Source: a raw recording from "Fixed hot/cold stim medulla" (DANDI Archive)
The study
The authors image live larval zebrafish while the water flowing past them is warmed and cooled, to ask how neurons of the medulla represent hot and cold stimuli. Planes were recorded one after another, each with its own run of about the same 18 min temperature sequence.

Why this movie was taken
It is one plane (index 5) of fish 92, 5 days old, nac -/-; Elavl3-H2B:GCaMP6s. It was not chosen for its content and may be uneventful. The indicator is in neuronal nuclei: each small spot is a nucleus, brighter when its neuron is active. One grey panel, aimed at the medulla; neighbouring regions may be included, and the picture may be rotated or mirrored. 171 frames, 0-1068 s, each a 6.3 s average (15 raw frames), so fast events are blurred. Pixels 0.893 µm; fixed contrast, gamma 0.75; light smoothing; no motion or bleaching correction; focus may drift. Approximate temperatures (°C): 24.4 at start; 19.1 at 79 s; 24.2 at 106-138; 29.1 at 161; 27.6 at 194; 32.2 at 223; near 31.3 to 309; 18.4 at 416; near 18 to 497; near 24.8 at 542-624; 31 at 661-731; near 25 at 814-868; near 18.3 at 931-971; near 27.5 at 1006-1021; 24.5 at 1052; 28.4 at end.

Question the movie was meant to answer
Does the brightness of nuclei in this plane vary with water temperature, and if so which nuclei, when and where?

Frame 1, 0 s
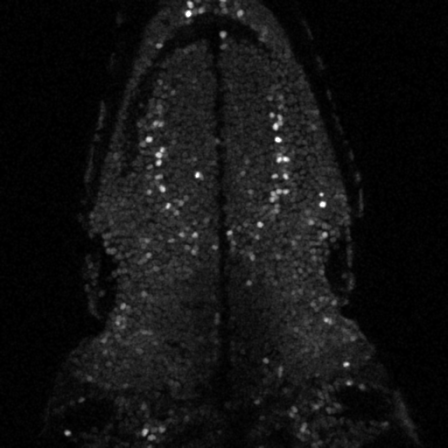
The larval hindbrain turns skin temperature into commands for swimming and turning. In earlier zebrafish work, trigeminal thermosensory neurons relay heating and cooling to the hindbrain, where some neurons follow the temperature level and others its rate or direction of change. This experiment tests whether medullary neurons respond to warming, cooling or both. Nuclear GCaMP6s reports calcium that rises after a neuron fires. The nuclear signal is slow, so sustained responses should show better than brief bursts.

The two halves of the brain lie on either side of a dark midline, densely packed with dim neuronal nuclei. The medulla fills the long tapering part, with its caudal end at the narrow tip. Beyond the level of the two lateral gaps the brain flares into more rostral hindbrain, probably including cerebellum, and at its edge probably the optic tectum.

At about 24.4 °C, before the first cooling, most neurons show low calcium signal. A sparse minority are bright, notably two roughly mirror-image longitudinal columns flanking the medial medulla, a looser scatter beyond the columns toward the flared end, and a cluster at the narrow tip. The paired columns suggest matched cell groups on the two sides. They may be tonically active, or simply express more indicator; only their changes with temperature can tell.

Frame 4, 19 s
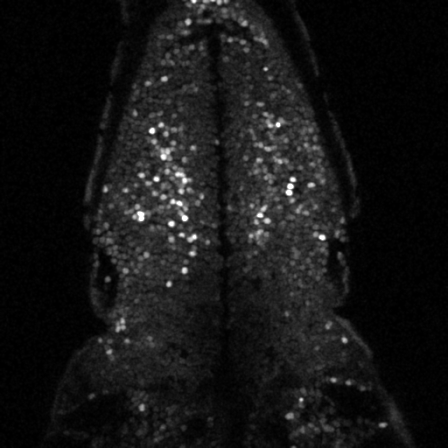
Cells deeper or shallower than the first ones probably came into the imaged plane here, so this is not yet a clean record of neurons switching on. By 6 s the paired columns are thinning, and by 13 s they have given way to a broad, two-sided scatter of bright medullary nuclei. The tissue changes too: the dark crescent at the narrow tip narrows and the gap along one lateral edge closes, which neuronal activity could not do. The first columns therefore cannot serve as a baseline for the nuclei seen now.

From 13 to 19 s the arrangement holds better, and many of the same nuclei brighten, including a lateral trio on one side and clusters on the other. Calcium is probably rising in these neurons. The water is still near 24.4 °C, so cooling cannot have started it; a spontaneous swim or struggle is likelier, and could also have shifted the tissue, while sharper focus may exaggerate the change. The cooling to about 19 °C at 79 s is a better test of temperature if the plane stays still.

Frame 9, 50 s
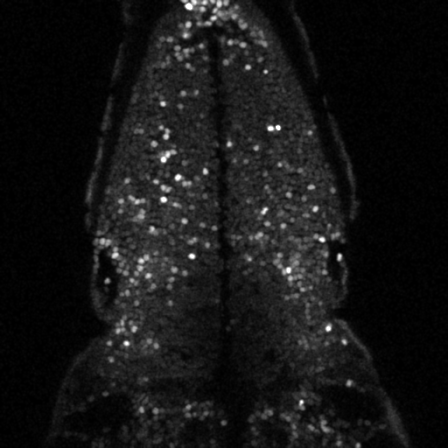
Most of the medullary burst seen at 19 s dies away within about 12 s, and activity then shifts to other neurons. The outlines and lateral gaps now hold nearly still while neighbouring nuclei diverge: the lateral trio fades to one nucleus by 31 s and is gone by 50 s, but a nearby pair toward the narrow tip stays bright. A large loss of focus would dim them together, so falling calcium is the better explanation, and the earlier brightening was probably activity too.

From 44 to 50 s, neurons beside the lateral gaps brighten on both sides, as do many at the narrow tip. Spread over several frames, this build-up fits sustained recruitment as the water cools toward 19 °C, perhaps by thermosensory input. Swimming or arousal could also drive it, and some focal drift may add to the changes near the flared end. Cooling preference would need these neurons to respond again on later cooling but not warming.

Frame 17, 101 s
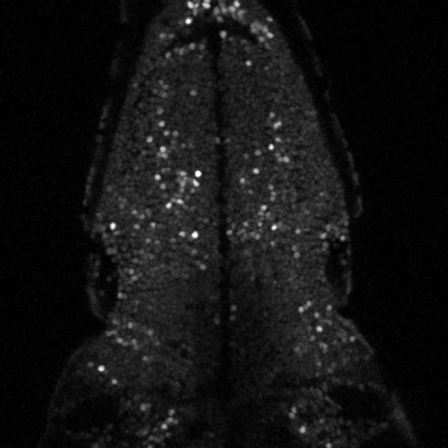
Through the coldest part of the step, neurons beside the lateral gaps and at the narrow tip hold or raise their activity. From 50 to 75 s the tissue stays nearly still while many of these nuclei brighten on both sides. Several large ones near one gap become bright by 69 s, while other medullary nuclei change little. This sustained, selective rise fits recruitment by cold or falling temperature, though arousal or swimming could also produce it.

The later dimming cannot be read so simply. At 82 s the lateral groups are still bright, but the dark crescent at the narrow tip is reopening. By 94 s it is broad, the lateral gaps have changed shape, and different nuclei fill the medulla. Rewarming toward 24 °C may have quieted cold-driven neurons, but many probably just left the imaged plane. The crescent resembles that at the start, near the same temperature, so the tissue may be shifting depth with temperature; if so, apparent cold responses could partly be movement.

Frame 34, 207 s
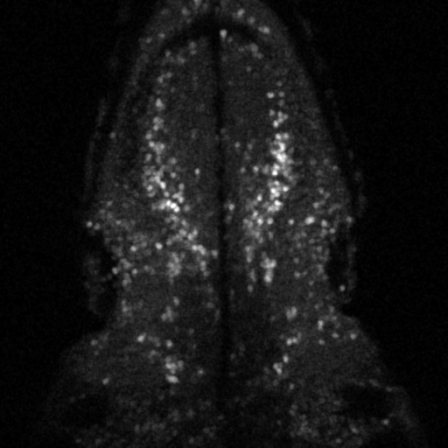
Neurons beside the lateral gaps are recruited on both sides during the first warming. Between 151 and 170 s, as water passes about 29 °C, these groups brighten while several medial nuclei keep their positions, so the tissue is matched well enough to favour rising calcium. Some neurons in the column on one side brighten too. This weakens the earlier cold-preference reading: the same regions are active in cooling and warming, although the individual cells may differ. They may signal temperature change of either sign, or arousal or swimming.

From 119 to 138 s, near 24 °C, a few neurons, including a caudal-to-rostral pair near the midline, stay active without a temperature step. The pair's loss by 151 s coincides with a plane shift.

At 207 s, with warming under way again, the paired columns dominate, but the nuclear mosaic blurs and the tissue outline changes. Columns like these were already bright at the start, near 24.4 °C, so they have probably moved back into the plane; heat may add activity, but this frame cannot show it.

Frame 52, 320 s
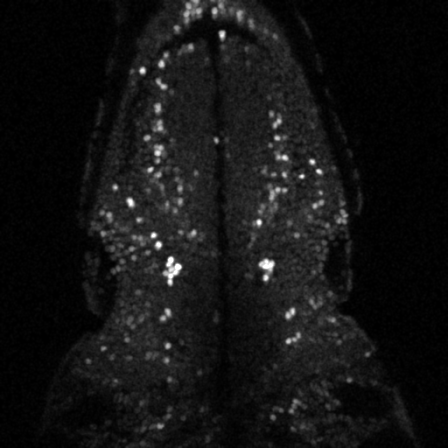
Neurons in the paired columns hold a high, nearly constant calcium signal through the heat plateau near 31 °C. From 226 to 308 s both columns stay bright in well-matched tissue, which fits sustained heat drive, although tonic activity or strong labelling would look the same. They thin on both sides by 320 s, as cooling begins, but the tissue changes plane over the same frames, so this loss cannot be read as falling calcium.

Neurons beside the lateral gaps behave differently: bright on both sides at the onset of heat, about 214 to 226 s, they dim by roughly a quarter by 264 s while the water stays hot. They probably adapt to warmth or follow its onset, though slow drift may contribute.

By 320 s a compact, mirror-image pair of clusters, level with the lateral gaps, is the brightest group, and neurons at the narrow tip brighten too. The clusters had already grown through the plateau. They brightened further at 283 s, when the tissue briefly moved toward the plane seen at 320 s, so their rise need not mean that they sense falling temperature. That brief shift came during steady heat, so depth does not follow temperature alone.

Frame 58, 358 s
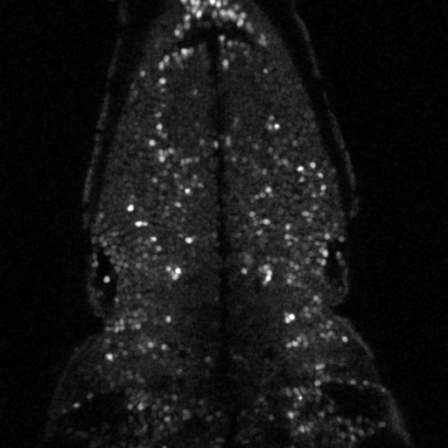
Cooling is accompanied by movement of the medulla through the imaged plane, so much of the turnover of bright neurons is not a change in firing. From 320 to 339 s the paired columns break up, different medial nuclei appear between them and the dark crescent at the narrow tip shrinks. The tissue also slides steadily along its length as the water cools, as it did during the first cooling, which supports a link between position and temperature. A similar break-up of the columns opened the recording at a steady 24.4 °C, so other movement contributes too.

The mirror-image clusters lose nuclei one by one and change shape even as the water keeps cooling. Cells leaving the plane probably explain part of this, so they give little support to a falling-temperature signal.

From 346 to 358 s the mosaic holds better. Neurons beside one lateral gap and at the narrow tip brighten while several medial nuclei stay steady, consistent with renewed recruitment by cooling, although arousal or residual drift could contribute.

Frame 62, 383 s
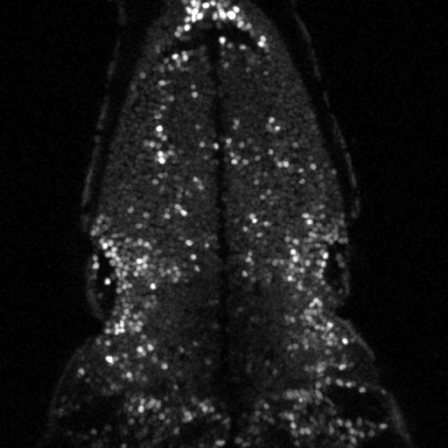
Neurons beside the lateral gaps are being recruited on both sides as the water cools through roughly 25 to 22 °C (interpolated), repeating the build-up of the first cooling step. The rise grows from frame to frame and is strongest after 371 s; by 383 s both groups are about twice as bright as at 346 s. A compact block of nuclei rostral to one gap is already resolved but dim at 358 s, and the same block becomes bright by 383 s, so calcium rises in cells that were in the plane. Neurons at the narrow tip also strengthen.

Meanwhile the mirror-image clusters fade, one side first, as does a lateral pair on the flank, while a nearby medial nucleus stays nearly constant. Their decline is probably partly falling calcium, though some cluster cells change, so slow drift contributes.

The sustained recruitment suggests neurons integrating falling temperature or responding to growing cold; slow nuclear calcium blurs that distinction. Since this region also brightened during warming, arousal or swimming remains possible. The cold plateau should separate level from change.

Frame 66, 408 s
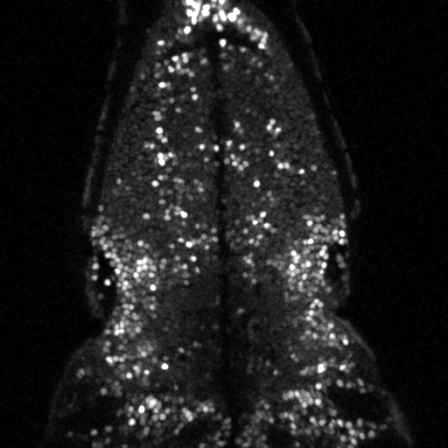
Neurons beside the lateral gaps are still being recruited as the water falls through roughly 22 to 18.5 °C (interpolated), and activity now extends into the medulla. The medial nuclei and the gap outlines match well from 383 to 408 s, yet dense groups next to both gaps gain many bright nuclei, most clearly between 396 and 402 s. A brief softening at 396 s may exaggerate that step but not the overall rise. At the narrow tip and along the midline, neurons also strengthen, including one medullary nucleus that is dim at 383 s and among the brightest by 408 s.

A few flank nuclei toward the flared end dim, and most medullary nuclei remain near baseline, so this is not a uniform gain in fluorescence. Cold-driven input could recruit these groups together, as in the first cooling; arousal or swimming could do the same. Cold may also slow calcium clearance, prolonging signals in cells already active. Falling temperature and cold level remain inseparable until the plateau.

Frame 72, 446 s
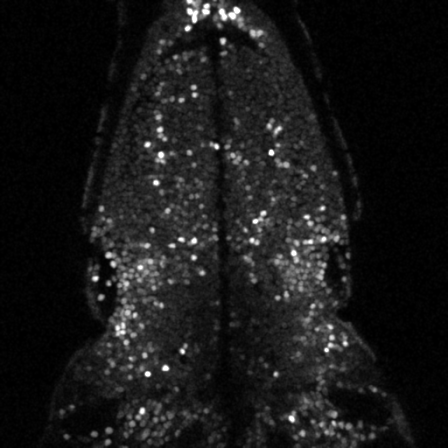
Many neurons beside the lateral gaps quieten while the water stays near 18 °C, so their input seems to adapt instead of tracking cold level. These groups are strongest on both sides at about 415 to 421 s, as cooling ends, then decline gradually to 446 s. Beside both gaps, patches of closely packed nuclei remain resolved but dimmer, which favours falling calcium over loss of cells from the plane. The lag probably includes slow clearance of nuclear calcium, perhaps prolonged by cold. Drive by falling temperature, or an adapting cold response, would fit; waning arousal or swimming would too.

The decline is not universal. A midline nucleus, a medial pair in the medulla and a few nuclei in the quiet medial region toward the flared end stay bright, as does much of the narrow tip. These could carry sustained cold drive or be tonically active. Slow depth drift also contributes: the dark crescent widens somewhat and the nuclear pattern at the flared end changes, so losses there are less secure.

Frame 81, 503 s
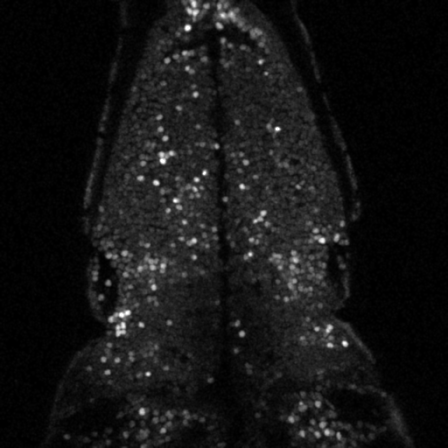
Neurons beside the lateral gaps keep losing activity through the cold plateau, which strengthens the case that they adapt. Adaptation is incomplete, however: just before rewarming, at 496 s, about a quarter to two fifths of their peak rise still remains after some 80 s of steady cold near 18 °C. A response driven only by falling temperature would probably have faded further, so a smaller part of the drive probably follows the cold itself, unless cold greatly slows nuclear calcium clearance. By 503 s, as rewarming has just begun, both groups are dimmer again, while a medial medullary pair stays identifiable but weakens. The decline is not smooth: a few closely packed nuclei on one side flare at 477 to 484 s and then fade, without an equal rise on the other side. With the water steady, this probably reflects spontaneous or swimming-related firing.

Individual medullary neurons also brighten briefly or persistently near the midline during steady cold, so temperature alone does not set activity here. A compact cluster on the rostral side of one gap remains bright, perhaps tonically active. The narrow tip also dims and blurs, and flared-end nuclei change, so slow drift contributes there and the tip's sustained cold drive looks less secure.

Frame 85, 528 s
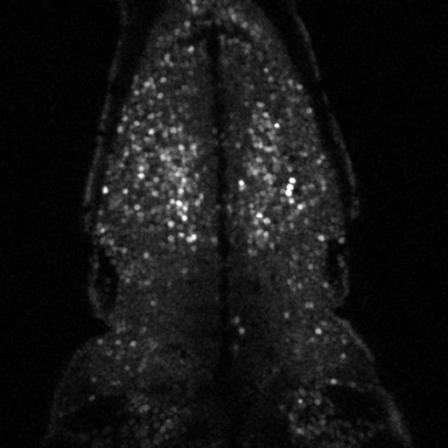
Neurons across the medulla are abruptly recruited on both sides as the water rewarms from about 18 toward 25 °C. Some nuclei on one flank brighten by 521 s, then within one frame broad bands on either side of the midline become active, including a very bright lateral trio. The lateral gap outlines, a medial nucleus, a lateral one and the midline pair toward the flared end stay in place, so much of this is probably a real calcium rise. The narrowing crescent, softer mosaic and changed flared-end nuclei show that depth shift also contributes.

Such synchronous onset could be a warming response, but also swimming or arousal; persistence and repetition at the next warming would help separate these.

Before this burst, the groups beside the gaps fade on both sides from 509 to 521 s, as expected if cold or cooling had driven them. The compact cluster I called perhaps tonically active fades too, so tonic firing now looks unlikely.

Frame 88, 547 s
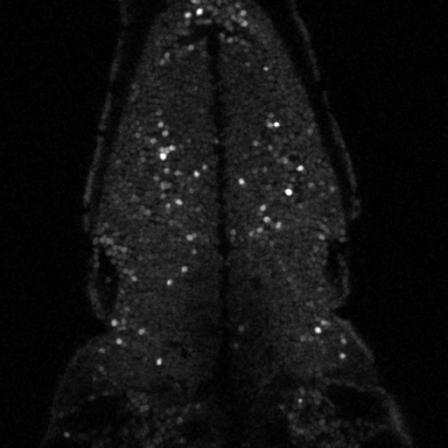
The broad medullary burst proves transient: most recruited neurons fall back toward baseline by 540 s, as the water reaches about 24 °C. Outlines and landmark nuclei stay in place, so the decline is largely calcium clearing after firing stops, although the sharper mosaic from 534 s suggests a small focus change too. In the lateral trio, two nuclei fade in turn while the third stays bright, as single-cell calcium decay would allow.

This burst engaged many of the same nuclei as the one at 13 to 19 s, including the same lateral trio, so the two look like repeats of one ensemble. The earlier burst came at a steady 24.4 °C, before any cooling, and near a plane shift. I therefore favour a swim or struggle, which could itself displace the tissue, over a simple warming response, although rewarming may have helped trigger this one.

Some neurons simply remain bright: a cluster in one column was already bright through the cold plateau, before the burst, so it reports neither the burst nor warming and is probably tonically active or strongly labelled. A medial nucleus weakens only slowly.

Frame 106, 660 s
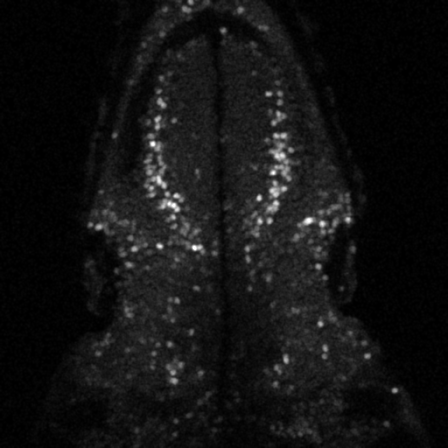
Another burst recruits medullary neurons on both sides at 565 s, while the water stays near 25 °C, so warming is not needed to trigger it. The lateral trio lights up again, then fades with most other recruited cells by 584 s; landmark nuclei and lateral gaps hold still, so calcium really rose and fell. The burst is smaller than at 528 s and reuses part of the same ensemble. Swimming, struggling or arousal, with shared premotor drive, fits both better than temperature.

The column cluster and a nucleus on the opposite side stay bright to 622 s at steady mild temperature, which fits tonic activity or strong labelling.

As water warms toward 31 °C, cells lining both gaps brighten by 641 to 647 s, while the dark crescent widens. By 660 s the tissue outline has changed abruptly and the paired columns dominate. The columns mostly moved into the plane, as during the first heating, strengthening the link between depth and temperature. The gap neurons began to brighten before that jump, so warming probably drives part of their rise, but gradual drift was already under way.

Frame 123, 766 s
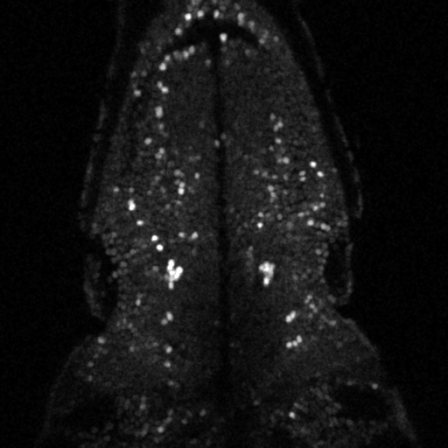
The paired-column neurons keep a high calcium signal through the second heat plateau, near 31 °C: from 678 to 729 s both columns hold their shape in well-matched tissue. This repeats the first plateau and fits sustained heat drive, but tonic activity or strong labelling would look the same. As cooling begins they thin by 748 s and break up by 766 s, when the outline widens and other medullary nuclei appear, so much of that loss is tissue moving through the plane.

The mirror-image clusters level with the lateral gaps also return in the same order. They emerge dimly by 697 s and strengthen to 735 s at steady heat in well-matched tissue, so their calcium probably builds slowly during heat, although some drift is possible. They become the brightest group by 748 s, but that step coincides with a sudden change of plane, so it says little about falling temperature. Slow integration of heat, or delayed relief from inhibition, could explain the gradual onset.

Neurons beside the gaps stay moderately active through the plateau, then fade slightly by 766 s. Early cooling from heat therefore has not visibly recruited them.

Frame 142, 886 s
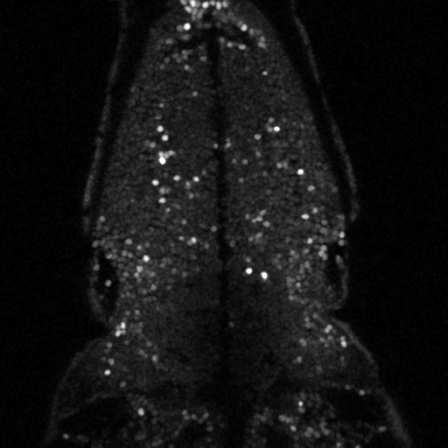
Neurons beside the lateral gaps are being recruited again on both sides as the water falls below about 25 °C. They are mostly dim from 848 to 873 s, then strengthen by 886 s along with neurons at the narrow tip. Medial nuclei and the gap outlines hold their places, so calcium probably rises. This third build-up, at about 23 °C (interpolated), supports a cooling-related drive engaged mainly below mild temperature. Their earlier brightening during warming still argues against a purely cold-specific response.

The mirror-image clusters shrink and dim from 766 s and are lost by 848 s. The crescent narrows meanwhile, so movement out of the plane contributes and falling activity cannot be isolated.

Other firing follows its own course. One flank of the medulla lights up on one side only at 867 s, when cooling has barely begun, and has largely faded by 886 s. Two medial neurons level with the gaps, on the same side, are bright by 873 s and stay so to 886 s. Such lateralised activity could accompany turning or be spontaneous; bilateral thermal input alone explains it poorly.

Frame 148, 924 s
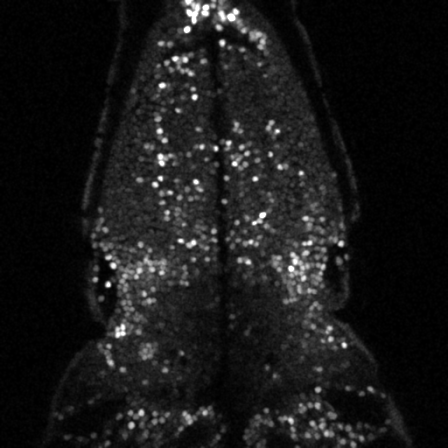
Cooling from roughly 23 to 19 °C (interpolated) recruits neurons beside both lateral gaps for the third time. Both groups brighten progressively, most strongly from 911 to 924 s, while a bright column cluster and the gap outlines stay in place, so this is mainly rising calcium. Neurons at the narrow tip strengthen too, and recruitment spreads into the medulla: a medial pair intensifies from 905 s, then many paramedian neurons brighten by 917 to 924 s. The repeat of the second cooling's order strengthens the cooling-related reading, although falling temperature and growing cold remain inseparable until the plateau.

Shorter events ride on this build-up. The two medial neurons seen at 886 s fade by 898 s, when neurons on the opposite flank flare and then largely subside by 905 to 911 s. This alternation between sides could reflect turning-related activity, but behaviour is not recorded. At the flared end, new nuclei and a compact one-sided cluster appear; depth drift may contribute there.

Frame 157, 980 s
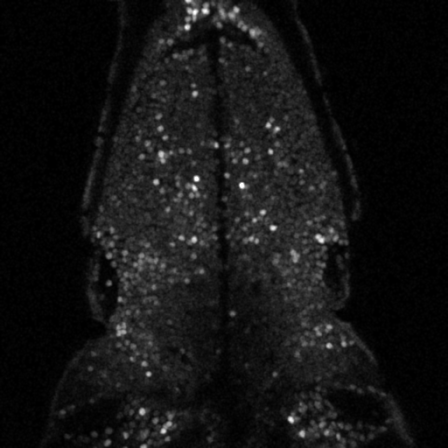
Neurons beside both lateral gaps respond most strongly as the cooling ends, near 930 s, then lose activity while the water holds near 18.3 °C. The fall is gradual to 967 s: patches of packed nuclei dim in place, while the medial medullary pair stays bright. This repeats the second cold plateau and supports adaptation, or drive by falling temperature, with slow nuclear calcium smearing the decline. Paramedian neurons recruited late in the cooling also begin to fade.

By 980 s, early in rewarming, the gap groups, the medial pair and the narrow tip have all dimmed sharply. Loss of cold drive and faster calcium clearance in warmer water could contribute. However, so broad a drop, with a small displacement of landmark nuclei, a wider crescent and missing flared-end nuclei, points partly to tissue movement.

A few medullary neurons do the opposite: one near the midline brightens at 967 s, before rewarming, and stays bright, so warming cannot have started its firing.

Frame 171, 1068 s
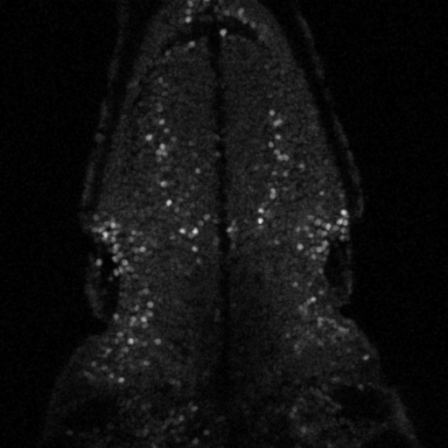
Rewarming silences the cold-recruited groups, and a small warm pulse then engages the neurons lining the lateral gaps again. These are dim at 993 s, brighter by 1011 s near 27.5 °C, and brightest near 1036 s, when the water has already begun to cool; they are dim again at 1055 s near 24.5 °C and bright on both sides at 1068 s as water reaches about 28 °C. The lag through 1036 s could be slow build-up of nuclear calcium, although gradual drift may add to it. The region therefore responds with warming as well as cooling, but the warm response is weaker and hugs the gap edges, whereas cooling also recruits the broad patches medial and rostral to them. The final rise coincides with changed tissue outlines and flared-end nuclei, so it is partly new cells entering the plane.

The paired columns also reappear at 1068 s, again during warming and again inseparable from the shift. A column cluster and an opposite-side nucleus stay bright from 1024 to 1055 s while the water cools mildly; they resemble the pair seen at 547 to 622 s and are probably tonically active or strongly labelled.

Overall, brightness varies with temperature most credibly beside the gaps during cooling below 25 °C; a warming response there is likely but weaker.

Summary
Larval zebrafish relay skin temperature, via trigeminal input in earlier work, to hindbrain neurons that shape swimming. Here nuclear GCaMP6s reports their slow calcium. Neurons beside the lateral gaps were recruited on both sides during three coolings (44-75, 358-421 and 886-930 s), reaching about two to four times their mild or warm level; the caudal tip rose with them. In the second and third, activity peaked as cooling ended and declined at steady cold, but a quarter to two fifths of the second rise remained at 496 s and vanished on rewarming. Cooling from heat down to about 26 °C did not recruit them. That fits an adapting response to cold better than falling temperature alone. Cells lining the gaps also brightened, more weakly, with warming (151-170, 641-647 and 1068 s). Paired columns stayed bright through both heat plateaus, and mirror-image clusters prevailed as heat ended. Bilateral medullary bursts at 13-19, 528 and 565 s faded within about 20 s and reused many of the same nuclei; the first and last came at steady mild temperature, so they probably reflect swimming or arousal. Tissue repeatedly moved through the plane, largely with temperature, replacing some neurons with others.

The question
Partly. Brightness varies with temperature most credibly in bilateral patches beside the lateral gaps, and at the caudal tip, during cooling below about 25 °C. The best-matched sequences are 358-421 s and 886-930 s; 446 s shows activity already declining in steady cold. Cold-recruited lateral patches that rise and then decline also appear in a shallower plane of this fish and in a second larva, so movement in this plane does not explain them. Warming engages cells lining the gaps: 0 and 1068 s share columns and several medial nuclei, yet these cells are roughly one and a half to two times brighter at 1068 s, near 28 °C. Column changes cannot be separated from depth shifts here: in similar planes the columns are as bright at 0 s (24.4 °C) as at 170 s (about 29 °C). Without behaviour, motion correction or complete single-cell traces, swimming, arousal and slower calcium clearance in cold remain alternatives, and cells preferring heat or cold cannot be assigned one by one.

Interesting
1. The mirror-image clusters and smaller groups on their rostral side return in nearly the same form at 320 and 766 s. They could be a discrete bilateral nucleus driven by prolonged heat. In the second plateau they grew from 697 to 735 s in well-matched tissue, which favours slow heat integration, but their later jump coincides with a plane change. Volumetric imaging with heat steps of varied length would test it.

2. Medullary bursts recruit both sides, and the same lateral trio joins all three. Their nuclei overlap strongly between 19 and 528 s and hardly at all with those recruited by cooling, so they may be a premotor ensemble active during swims or struggles. In a second larva similar bursts came with rewarming, at 106, 527 and 998 s, with smeared nuclei that suggest movement, so rewarming may promote them. I am fairly confident the rises are neuronal, but not of their cause. Tail tracking, then repetition under paralysis with fictive motor recording, would separate motor drive from movement.

3. One-sided firing shifts from one flank (867 s, as cooling starts) to medial neurons on the same side (873-886 s) and then the opposite side (898 s). This could reflect turning-related alternation; confidence is low from a single sequence. Faster imaging with tail direction recorded, and silencing of one side, would test it.

